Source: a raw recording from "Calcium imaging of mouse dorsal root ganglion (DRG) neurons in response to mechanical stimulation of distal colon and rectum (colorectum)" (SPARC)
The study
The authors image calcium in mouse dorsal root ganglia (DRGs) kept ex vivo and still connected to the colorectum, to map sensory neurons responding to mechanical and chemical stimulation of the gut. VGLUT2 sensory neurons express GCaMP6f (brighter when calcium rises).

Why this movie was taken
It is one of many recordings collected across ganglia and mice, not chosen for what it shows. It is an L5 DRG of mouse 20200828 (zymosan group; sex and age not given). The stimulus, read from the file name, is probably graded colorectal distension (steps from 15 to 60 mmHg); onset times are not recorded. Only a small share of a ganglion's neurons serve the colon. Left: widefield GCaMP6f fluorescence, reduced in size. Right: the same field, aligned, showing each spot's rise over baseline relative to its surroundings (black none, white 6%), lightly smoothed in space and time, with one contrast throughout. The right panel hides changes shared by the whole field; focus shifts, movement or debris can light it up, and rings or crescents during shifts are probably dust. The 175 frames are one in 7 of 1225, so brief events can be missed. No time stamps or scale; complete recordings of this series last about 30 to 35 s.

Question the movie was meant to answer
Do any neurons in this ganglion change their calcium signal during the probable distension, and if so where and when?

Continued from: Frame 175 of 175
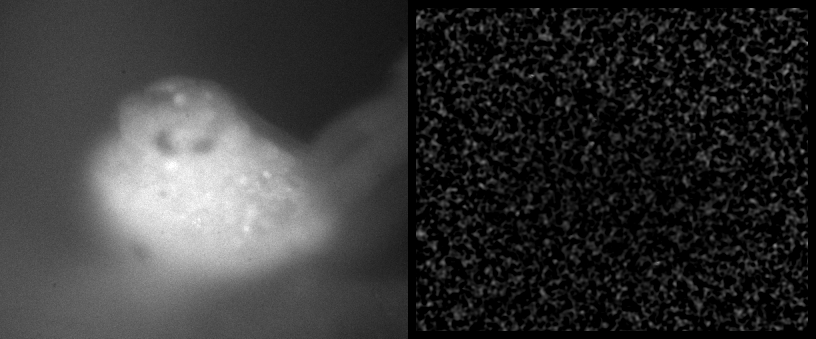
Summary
DRG neurons carry signals from the gut toward the spinal cord. Stretch depolarizes their endings, and spikes that invade the soma let in calcium, which GCaMP6f reports in VGLUT2 neurons. Times here are estimates, assuming about 0.2 s per sampled frame.

The ganglion was pulled out of place four times, at about 1.4 to 6 s, 8 to 13 s, 14 to 19 s and 21 to 26 s (from frames 8, 40, 73 and 106). Each pull lasted about 5 s and was larger than the last, so they probably mark the four distension steps.

No soma clearly responded to the first. During the second, a neuron in the middle of the ganglion raised its calcium within about half a second (frames 42 to 43), held 6 to 7% from about 9 to 10.5 s (frames 47 to 53), and fell to baseline by about 14 s. A second neuron in the upper lobe rose from about 9 s (frame 46), peaked at 3 to 4% near 12 s (frame 59) and faded by about 14 s. Both probably fired repeated spikes, then slowed or stopped while pumps and stores removed calcium. Both declines began before the tissue was released. Neither cell fired detectably during the larger third and fourth displacements, and the ganglion stayed at rest to the end.

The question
Yes, probably two neurons changed their calcium. The middle soma, on the blunt-end side of the bright cluster, is certain: compact, fixed, brighter in the raw fluorescence, with a smooth rise, plateau and fall. The upper-lobe soma is probable: a dust speck lies over it, but its rise and fall occurred while the dust stood still, and larger displacements later did not reproduce it. A third, very faint site in the blunt half recurred at under 1% and remains only a candidate.

The pulls supply approximate stimulus times. A recording from another mouse labelled as distension moved at the same frames, while a mucosal shear recording showed one long shift instead. An earlier study from this kind of preparation used four 5 s steps at 15, 30, 45 and 60 mmHg (PMC6513768). The second pull is then probably the second pressure. The timing fits a stretch response, but one coincidence does not prove it. Silent cells may still have fired sparsely, lain out of focus, or lacked indicator.

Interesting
1. Both neurons fired during the second step and not during the larger ones. In the earlier study all seven L5 afferents were high-threshold, a class that answers 30, 45 and 60 mmHg (PMC6513768), so these cells do not fit it. In the companion recording of this ganglion, a soma at the middle neuron's place brightened late in the third displacement and was already fading before the first. Desensitization, variable firing or spontaneous bursts could explain this. Repeated steps with logged pressure, and no-stimulus recordings, would test it.

2. The ganglion's displacement grew from step to step, so movement may serve as a built-in record of the stimulus. I am fairly sure of this link. Contraction is less likely if the bath contained nifedipine, as in the published preparation (PMC6513768). Logging valve times, or distending with the nerve cut, would check it.

3. The upper-lobe neuron peaked about 2 s after the middle one reached its plateau, under the same steady displacement. Different thresholds, firing rates or calcium handling could do this, or the two may be unrelated. Both were inconspicuous at rest while the bright somata gained no calcium, so resting brightness may not predict responsiveness. Colonic retrograde labelling and high-potassium depolarization at the end would show which cells supply the gut and which can respond.

